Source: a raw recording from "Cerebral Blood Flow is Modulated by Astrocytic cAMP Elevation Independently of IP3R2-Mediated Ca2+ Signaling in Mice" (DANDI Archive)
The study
Astrocytes wrap the brain's blood vessels. The authors ask whether raising astrocyte cAMP changes vessel diameter, and whether this needs calcium release through IP3R2. bPAC, a bacterial enzyme that makes cAMP under blue light, is expressed in mouse cortical astrocytes by AAV.

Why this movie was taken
One of many recordings, including control mice; not selected for what it shows. Awake female, 12 weeks, with bPAC; the strain field names an Itpr2 (IP3R2) mutant line, but whether this animal is a knockout is not stated. Somatosensory cortex from above, one-photon macroscope. Albumin-mScarlet labels plasma, so surface vessels are bright; neither cAMP nor calcium is shown. Left: fluorescence. Right: smoothed change from the first 14 s (grey none, white brighter, black dimmer; ±5%). Bright lines on both walls mean widening, dark lines narrowing, one of each movement. Clip 0-89.4 s, 150 frames, 0.6 s apart (three raw frames averaged), an excerpt of a longer recording. Blue light 14.2-15.2 s; its leak can dim all vessels during the pulse. Sideways shifts were corrected and broad brightness changes divided out; slow, even vessel brightening can come from background bleaching. Scale not recorded.

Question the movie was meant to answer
Do surface vessels change diameter after the blue-light pulse, and if so which, when and in what direction?

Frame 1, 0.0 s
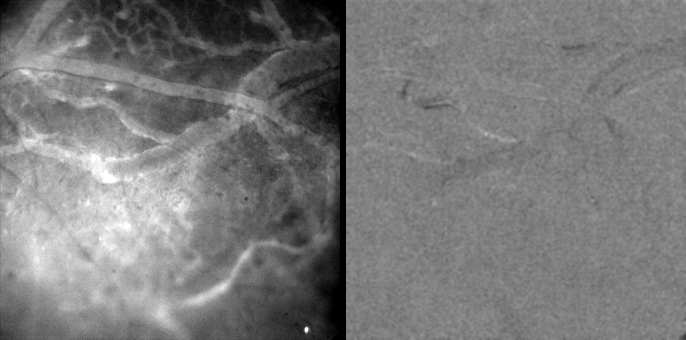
Pial arteries and veins on the surface of somatosensory cortex carry albumin-mScarlet in their plasma, so each lumen stands out while the vessel walls and astrocytes stay unseen. Smooth muscle encircling the arteries sets their calibre through its tone: contraction narrows the lumen, relaxation widens it. Veins have little muscle and change mostly passively. Astrocytes line the pial surface and wrap vessels entering the cortex. In other work their signals, including potassium and arachidonic acid products, can dilate or constrict arterioles, and IP3R2 releases much of their stored calcium. Here blue light will drive bPAC to make cAMP in astrocytes, testing whether that alone shifts vessel tone; this animal's IP3R2 status is unknown.

No pulse has been given yet, so this is resting tone. Broad trunks join and cross, and a thinner, winding branch runs between two of them; artery or vein identity cannot be settled from one frame. Most vessels match their 14 s average, but the winding branch has short dark and bright edges along its course. These are mixed in sign rather than paired along both walls, so they suggest slight displacement or uneven spontaneous tone changes in an awake animal, not clear widening or narrowing. The hazy glow below probably comes from out-of-focus plasma.

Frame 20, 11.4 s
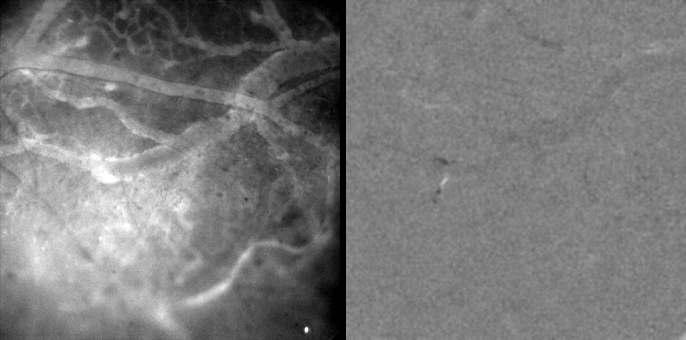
The vessels end this stretch of rest close to their average calibre, but tone and flow both changed along the way. The long trunk narrows by about 3% at 1.2 to 1.8 s, with dark lines along both walls, then widens by about 6% at 7.2 to 7.8 s, with bright pairs that pass the crossing, and is back by 9.0 s. The vessel meeting its far end widens with it. Paired changes in both directions suggest an artery whose muscle tone fluctuates, though passive distension during movement would look similar.

The winding branch dims slightly from about 1.2 to 6 s. At 7.2 s its far half darkens, the half nearest the broad lower trunk brightens, and a thin bright stream leaves along that trunk's near wall. Label then advances away from the lower trunk, filling most of the branch at 8.4 s and only its far half at 9.0 s; all is gone by 9.6 s. Muscle is unlikely to produce these lumen-filling changes. Plasma-rich and red-cell-rich blood probably shifted, briefly out and then in.

bPAC has not been driven yet, so none of this is a light response. Label has begun to enter the small side branch from its trunk end.

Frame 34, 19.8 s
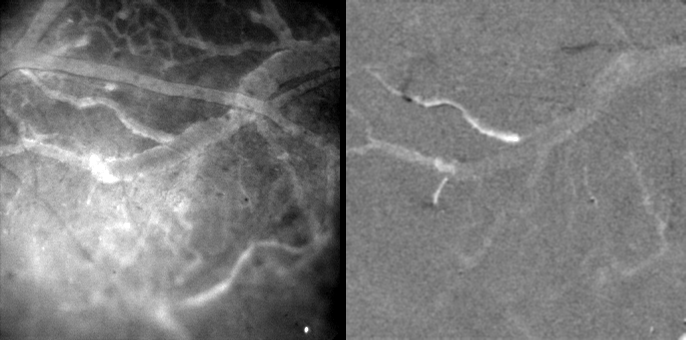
The long trunk widens twice just after the pulse and returns to near its resting calibre each time, so no sustained change in tone has appeared. It is 2 to 3% narrower than average before the light, with dark wall lines at 12.6 s; bright pairs continue past the crossing by 15.6 s (about 5% wider), weaken at 16.8 s, and return more strongly at 17.4 to 18.0 s (nearly 7%) before vanishing by 19.2 s. Paired changes on sharp walls suggest an artery. The first widening comes within about 1.4 s of light onset, but arteries in two control mice of this study also widen by roughly 5 to 15% within 1 to 3 s of the same pulse. Arousal, or direct relaxation of muscle by light, as reported in anaesthetised naive mice [PMC5290324], therefore explains it without astrocyte cAMP. The general dimming at 14.4 s is probably light leak.

The winding branch is dark across its lumen at 15.6 to 16.8 s and bright by 18.0 s, more so now, as the upstream limb of the broad lower trunk also brightens. It joins that trunk, so it is probably a venule whose red cell and plasma mix is shifting. The small side branch was filling before the pulse, and label reaches its tip by 15.6 s.

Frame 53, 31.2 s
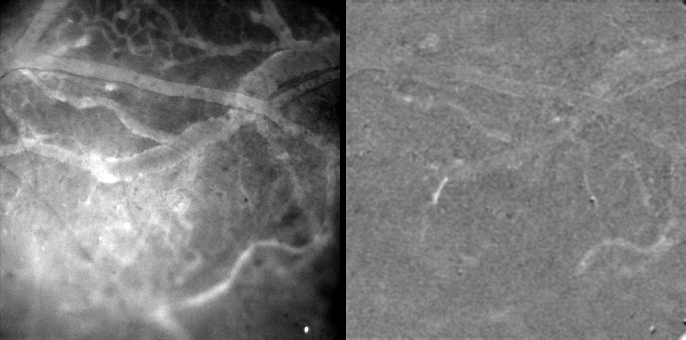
The long trunk, probably an artery, widens repeatedly at intervals of about 3 s without holding the change, so the pulse has produced no sustained change in tone by 17 s after light onset. Bright wall lines run past the crossing at 21.0 to 22.2 s (about 7% wider), again at 24.6 to 25.2 s (4%) and 27.6 to 28.2 s (6%), with calibre near rest between them; only about 3% remains now. Smooth muscle may be relaxing in brief episodes, but the 7.8 s event before light looked much the same, so arousal or movement remains as plausible as astrocyte cAMP.

The winding venule cycles with these episodes. During each one its far half is dark, its lower-trunk half is bright, and a thin bright stream leaves along the trunk's near wall (20.4 to 22.2, 24.6, 27.6 to 28.2 s), as when a vein drains into another with little mixing. Label then advances away from the trunk and fills the branch at 23.4, 25.8 and 28.8 s, back near baseline by 30.6 s. Probably its flow alternates, out and then in, with plasma-rich and red-cell-rich blood exchanging rather than calibre changing. The small side branch stays bright along most of its length.

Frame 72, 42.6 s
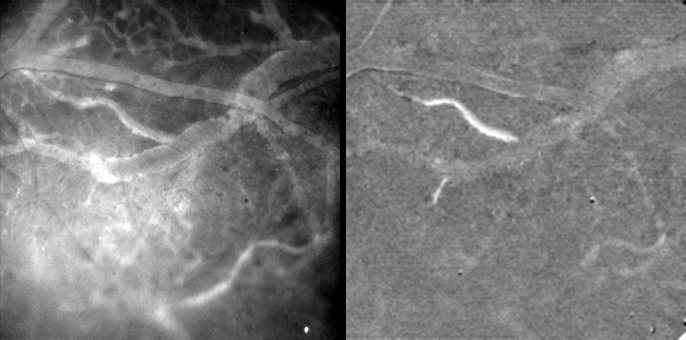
The long trunk, probably an artery, makes its largest and longest widening so far about 26 s after light onset, and it is already fading. Its walls move apart from 38.4 s, reach about 12% at 40.2 s, stay above 10% to 41.4 s, and are still about 6% wider now. Bright pairs run past the crossing, and the vessel meeting its far end widens too, so smooth muscle is probably relaxing along a connected arterial stretch; the broad lower trunk shows no matching wall lines. This is twice the size of the spontaneous event before light. In other awake mice running dilates pial arteries strongly [PMC7556878]; movement is not recorded here, so arousal and a late astrocyte effect cannot be separated.

The winding venule splits dark and bright at 33.0 s, again sending a bright stream into the lower trunk, then fills and fades by about 36 s. A weak arterial widening of 3 to 4% accompanies this. Label builds again from the lower-trunk end from 39.6 s, and fills most of the venule now, after the artery's peak. The lower trunk brightens across its lumen without wall lines. Arterial widening and venous exchange therefore tend to go together, the venule filling last.

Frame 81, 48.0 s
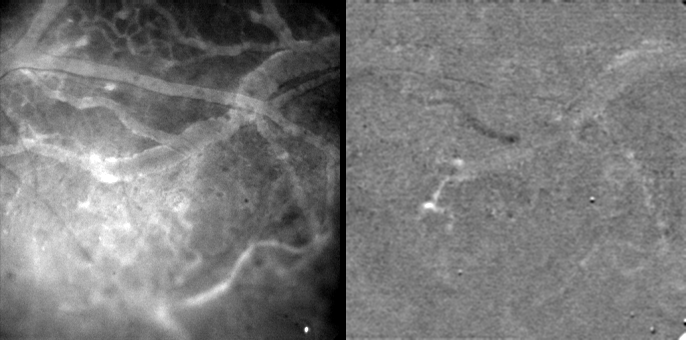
The long trunk, probably an artery, has no sustained dilation 33 s after the pulse. It is near rest by 43.8 s, widens about 6% at 45.0 to 45.6 s with bright lines past the crossing, loses more than half of that by 46.2 s and the rest by 46.8 s, and is slightly narrower than rest now, with faint dark lines. A rise and fall of under 3 s is brisk for smooth muscle, so passive distension during a pressure surge may contribute, and a small focus shift is possible; astrocyte cAMP seems a poor fit for so brief an episode.

The winding venule is exchanging its contents again. Label appears at its lower-trunk end at 44.4 s with a faint stream leaving along the trunk's near wall, then climbs against a dark far half through 46.2 s and fills the branch by 46.8 s; its lower-trunk half is dark now. The advancing front moves away from the lower trunk, so this connecting venule probably reversed flow and drew in plasma-rich blood. The small side branch newly brightens at its far tip, perhaps another plasma shift.

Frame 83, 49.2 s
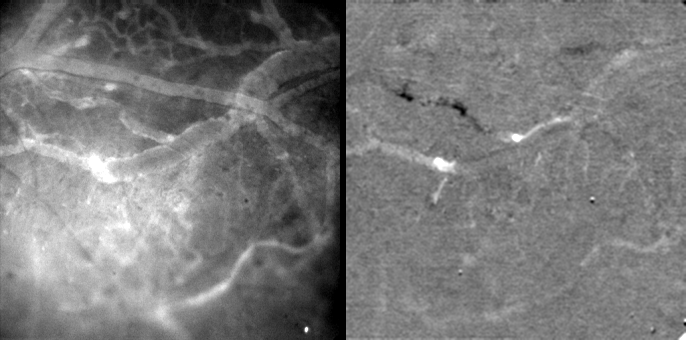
The winding venule is draining into the lower trunk again. Its trunk-side half loses its darkness by 48.6 s as a bright spot forms at the junction. By 49.2 s a sharp bright stream runs from there along the trunk's near wall toward the crossing, as plasma-rich blood would when carried off with little mixing. Following the inflow that filled it at 46.8 s, this supports flow that alternates. Its far half is now dark in broken patches, probably from packed red cells replacing plasma, although local collapse of this thin-walled vessel is possible.

The trunk's upstream limb also brightens up to where the small side branch joins, while the side branch's tip loses its brightness. Plasma-rich blood is therefore probably shifting across several connected veins, in about a second.

The long trunk's faint dark wall lines have given way to a barely visible bright pair near the crossing, so the presumed artery is about 2% wider than rest 35 s after light onset. The venous surge is already strong while the artery has only begun to widen, so arterial dilation is unlikely to have started it; a shared movement or pressure change could drive both.

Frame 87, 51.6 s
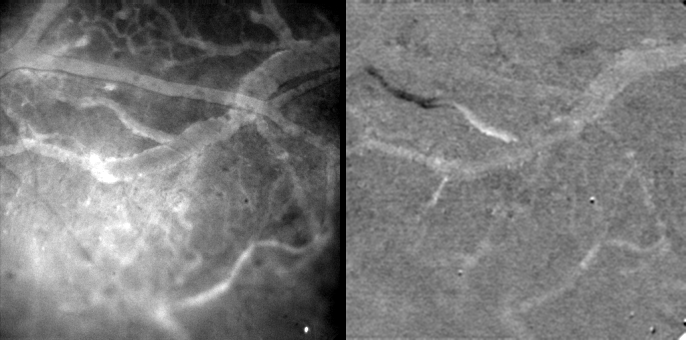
The winding venule empties of plasma label and then refills from the lower trunk, while the long trunk, presumably an artery, widens and recovers within about 2 s. The venule's dark patches thicken and reach the junction by 50.4 s, as the bright stream leaving it shrinks. From 51.0 s bright plasma enters at the trunk end and pushes the dark column back, filling the nearer half by 51.6 s. This orderly sequence supports alternating flow. The lumen nearly vanishes into the tissue before refilling, so squeezing of its thin wall is about as likely here as packed red cells.

Paired bright lines run along the artery past the crossing at 49.8 to 50.4 s, when it is nearly 9% wider, and are almost gone at 51.6 s. Because the venous discharge was already strong when the artery began to widen, a shared pressure or movement event is probably driving both; astrocyte cAMP still has no sustained effect on calibre about 37 s after light onset.

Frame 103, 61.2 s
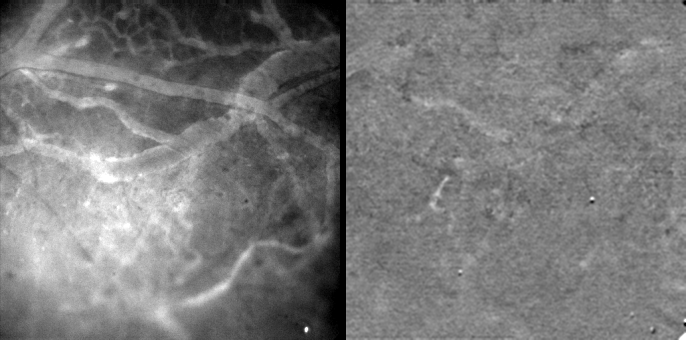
The winding venule keeps exchanging its contents, while the long trunk, presumably an artery, widens briefly and is near resting calibre 47 s after light onset. Two venous cycles run in this stretch. In the first, label sits at the venule's lower-trunk end at 53.4 s; at 54.0 s a strong bright stream leaves along the trunk's near wall as the far half breaks into dark patches, and label then advances to mid-branch by 55.2 s and the far half by 55.8 s. In the second, label enters at the trunk end from 56.4 s, fills most of the venule by 58.2 s, and lies in the far half at 59.4 s, fading by now. Columns passing away from the trunk favour red cell and plasma exchange over the wall squeezing I raised at 51.6 s.

The artery widens about 3% at 54.0 s and 5% at 57.6 s, each time as the venule exchanges, then falls slightly below rest at 60.0 s.

The side branch darkens as the venule fills, then regains label from its trunk end, leaving a dark remnant near its tip at 59.4 s. Small pressure differences are probably redistributing red cells among connected veins. With similar shifts before the light, astrocyte cAMP is not needed to explain this.

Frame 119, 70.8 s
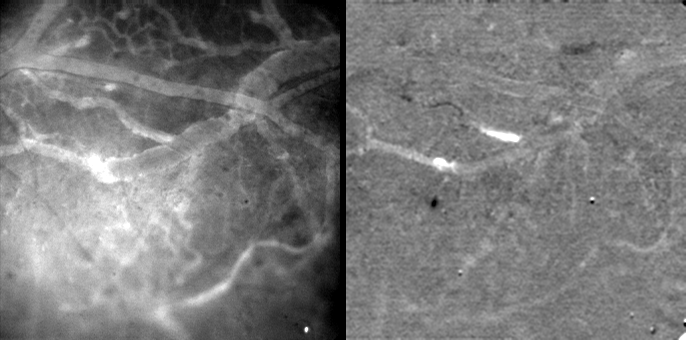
After a quiet spell the connected veins exchange plasma and red cells again, and the long trunk, presumably an artery, widens briefly twice. Between 61.8 and 67.2 s the artery stays within about 2% of rest and the winding venule shows only weak changes. Paired bright wall lines then appear at 67.8 s, peak at 68.4 s at about 6%, fade by 69.6 s and return at 70.8 s at about 4%. These are weaker than at 40.2 s, so they are probably further modest dilations or pressure distensions; their lateness gives no clear link to cAMP.

The lower trunk brightens across its lumen at 66.0 s, fades by 67.8 s and returns by 69.0 s without wall lines, suggesting changing plasma content rather than calibre. The winding venule is bright at its trunk end at 67.8 s and mainly in its far half at 69.0 s. It is now intensely bright at the trunk end again, its far half a thin dark thread. This fits repeated plasma inflow against packed red cells, though narrowing could also produce the thread.

By 70.8 s the side branch loses its label, leaving a dark tip, as the trunk's upstream limb brightens, most strongly near their junction. The branch may have emptied there, but the limb's long bright stretch implies a wider venous shift.

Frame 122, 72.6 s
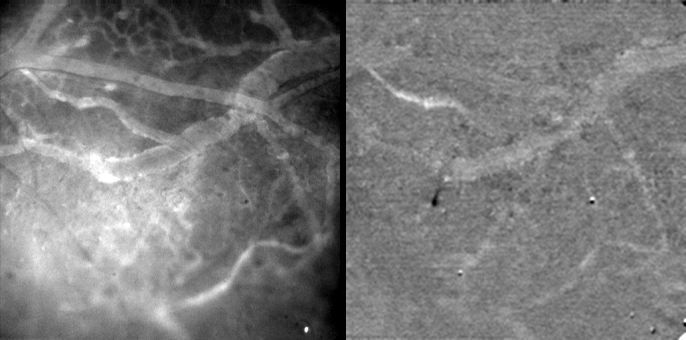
The winding venule carries a plasma-rich column from the lower trunk along its length in under 2 s. The bright front reaches mid-branch by 71.4 s, pushing the dark thread ahead of it into the far half. Label fills most of the branch at 72.0 s, and by 72.6 s only the far half stays bright as the trunk half returns to baseline. Because the dark segment moved ahead of the plasma, it was more likely packed red cells than the narrowing I allowed at 70.8 s.

Plasma is probably also passing down the larger vein: its upstream limb fades by 72.0 s, while the stretch from the side-branch junction past the crossing brightens across its lumen by 72.6 s. The side branch's dark remnant extends toward the trunk at 71.4 to 72.0 s, then thins.

The presumed artery's paired wall lines persist at 71.4 s and are nearly gone by 72.6 s, ending another brief widening. Nearly a minute after light, pressure or flow fluctuations still explain this better than a sustained cAMP effect.

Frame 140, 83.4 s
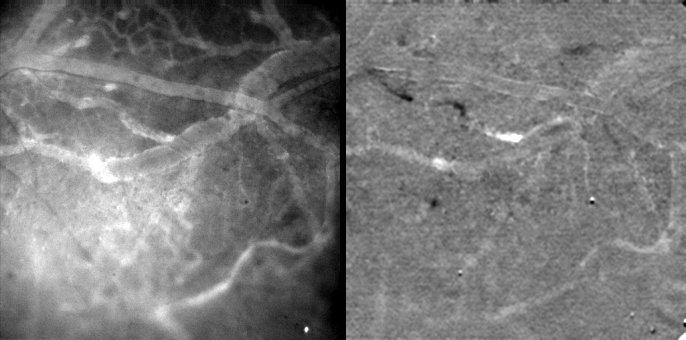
The winding venule repeats its cycle, twice discharging plasma into the lower trunk and drawing label back inward, which makes alternating flow more likely than isolated disturbances. A plasma column enters at 73.8 s and passes to the far half by 75.0 s. At 76.2 s and again now, the lumen breaks into dark patches, the junction brightens, a stream hugs the trunk's near wall, and the upstream limb brightens, most where the side branch joins. Between these discharges, plasma fills the trunk half at 78.0 s against a dark far half, spreads along the whole venule by 78.6 s, and evens out by 79.8 s. A smaller column passes at 81.0 to 81.6 s.

The side branch refills from its trunk end by 73.8 s, loses label from its tip at 76.2 s, carries it to the forked tip by 79.2 s, and has lost it now, leaving a dark tip.

The presumed artery shows modest widenings of 4 to 5% at 74.4 s and again from 76.2 to 79.2 s, little at 79.8 to 82.2 s, and about 6% now, 69 s after light onset. Fine lines and brightening also appear in other vessels, so the present event is probably shared pressure, arousal or movement, with a focus shift possible. Sustained cAMP-driven dilation remains unsupported.

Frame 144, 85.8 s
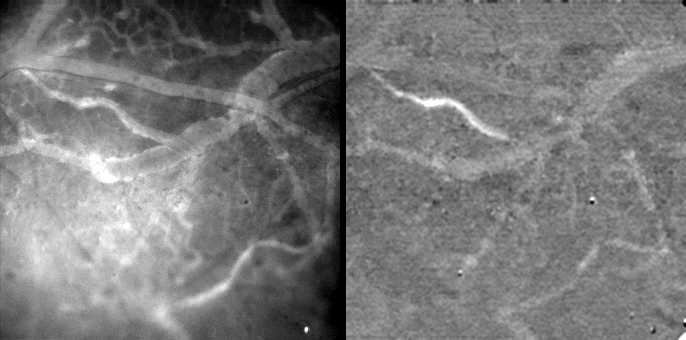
The winding venule reverses from discharging plasma to drawing it in from the lower trunk. Its outgoing stream shrinks at 84.0 s and is gone by 84.6 s, when the label lengthens inward from the junction. The dark column retreats ahead of this front into the far half by 85.2 s, and plasma fills the whole branch by 85.8 s. This orderly displacement again favours packed red cells being pushed along over local collapse.

The presumed artery's paired wall lines are clearest at 84.0 s and continue past the crossing, then fade at 84.6 to 85.2 s and are essentially gone now, 71 s after light onset. Venule refilling as the artery recovers repeats the order at 50 to 52 s, so a passing pressure or movement event probably reverses the small pressure difference driving venular flow. The upstream limb loses its bright patch while the lower trunk brightens mildly across its lumen, probably as plasma spreads through it. Calibre shows no sustained response attributable to cAMP.

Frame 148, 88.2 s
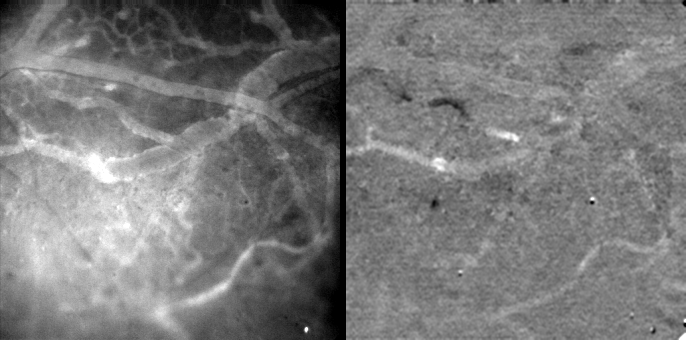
The connected venules run through another fill-and-empty cycle, and the presumed artery widens only slightly, about 4% above rest 74 s after light onset. The winding venule's plasma column passes into its far half by 86.4 s and is gone by 87.0 s. At 87.6 s dark patches, probably packed red cells, appear in its lumen as a bright stream leaves its junction along the lower trunk's near wall. By 88.2 s the stream has gone and label extends inward again: another reversal within about 0.6 s.

The side branch fills to its forked tip by 87.0 s, then loses label from the tip first while a bright patch forms where it joins the trunk. It has a dark tip now, so it probably emptied into the trunk as the upstream limb brightened.

Discharges near 76, 83 and 87.6 s are irregularly spaced. In the latest, faint paired arterial wall lines emerge with the stream and are still faint as label re-enters, so even this weak arterial episode accompanies a venous one. Its small size beside a vigorous exchange suggests pressure fluctuations shared across the network rather than arterial dilation or astrocyte cAMP alone.

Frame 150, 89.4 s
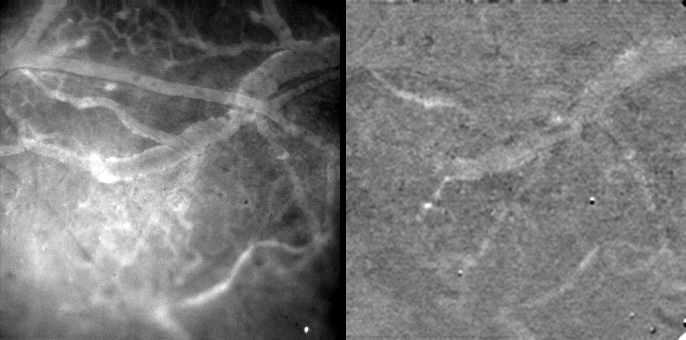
The winding venule carries another plasma column away from the lower trunk, completing the inflow that began at 88.2 s. Label fills its trunk half by 88.8 s as the dark patches clear ahead of it. By 89.4 s only the far half is bright, which again fits packed red cells being displaced rather than wall collapse.

The upstream limb loses its brightness as the lower trunk brightens across its lumen, past the crossing, so plasma-rich blood is probably passing down the vein. The side branch's dark tip shrinks, then label reaches from the trunk to a bright tip, probably by refilling.

The presumed artery loses its weak widening by 88.8 s and ends within about 2% of resting calibre 75 s after light onset. Across the clip its widenings lasted roughly 1 to 4 s, and one came before light. Arteries in control mice also widen just after the pulse, so this recording shows no sustained dilation or constriction attributable to astrocyte cAMP. Later effects, bPAC activation and IP3R2's role remain untested here.

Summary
Smooth muscle sets the calibre of pial arteries, while thin-walled veins follow pressure and flow. Astrocytes can influence both indirectly, and here light should raise their cAMP through bPAC.

The long straight trunk, probably an artery, widened briefly and repeatedly without holding the change. It widened by about 6% at 7.8 s, before light, then at 15.6 (5%), 18.0 (7%), 22.2 (7%), 25.2 (4%) and 28.2 s (6%). The largest and longest episode reached about 12% at 40.2 s; later ones came at 45.0 (6%), 50.4 (9%), 57.6 (5%), 68.4 to 78 (4 to 6%) and 84.0 s (9%). Each lasted roughly 1 to 4 s, and calibre ended within about 2% of rest. The vessel at its far end widened in step; the broad lower trunk, a vein, did not.

The winding branch, probably a venule joining the lower trunk, changed across its lumen rather than at its walls. Before and after light it repeated one cycle: dark far half, bright stream leaving along the trunk's near wall (7.2, 20.4, 24.6, 27.6, 45.0, 49.2 to 50.4, 54.0, 76.2, 83.4, 87.6 s), then a bright front running inward from the junction. Probably plasma-rich and red-cell-rich blood moved back and forth between connected veins under small pressure differences.

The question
The movie answers this partly. The presumed artery widened after the pulse, first at 15.6 s, about 1.4 s after light onset, and repeatedly afterwards. Five widenings above 4% fell in the 14 s after light onset against one in the 14 s before, but that baseline is short. Arteries in two control mice also widened just after the same pulse, by about 5 to 15%, and recovered within roughly 10 s, so the early response needs no bPAC; arousal or direct light-driven relaxation, known in anaesthetised naive mice [PMC5290324], could cause it. Those controls lacked this animal's large later episodes, but it also fluctuated before light, so these cannot be assigned to cAMP. No vessel showed clear lasting widening or narrowing through 89.4 s. Narrowing of 2 to 3% (1.2 to 1.8, 10.8 to 14.4, 48.0, 60.0 s) was brief. The winding venule's strong changes probably reflect its contents rather than calibre. Small or later changes could be missed. One animal of unstated IP3R2 status, without a cAMP readout, cannot test mechanism.

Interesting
1. The winding venule appears to reverse flow repeatedly, including before light (7.2 to 9.0 s): streams leave (49.2, 54.0, 83.4 s), then fronts travel the branch inward in about 1 to 2 s (51.0 to 52.2, 84.6 to 85.8 s). It may bridge veins at nearly equal pressure. I am moderately sure; faster imaging of labelled red cells would give direction and separate exchange from wall collapse.

2. Arterial widening and venous exchange are coupled. The venule's trunk half is brightest near the artery's peak and its middle fills about 1.2 s later, while the discharge tends to begin slightly earlier. Breathing, movement or arousal may drive both. I am fairly sure of the timing, not of the cause; simultaneous locomotion, pupil, respiration and pressure recordings, with a vessel-independent focus reference, would test this.

3. The small side branch empties as the trunk's limb brightens near their junction (70.8, 83.4 s) and refills from its trunk end (73.8, 89.4 s), so venous exchange may extend to smaller tributaries. I am moderately sure of the timing, less of the cause; two-photon line scans of both branches, over long baselines without light, would test the coupling.

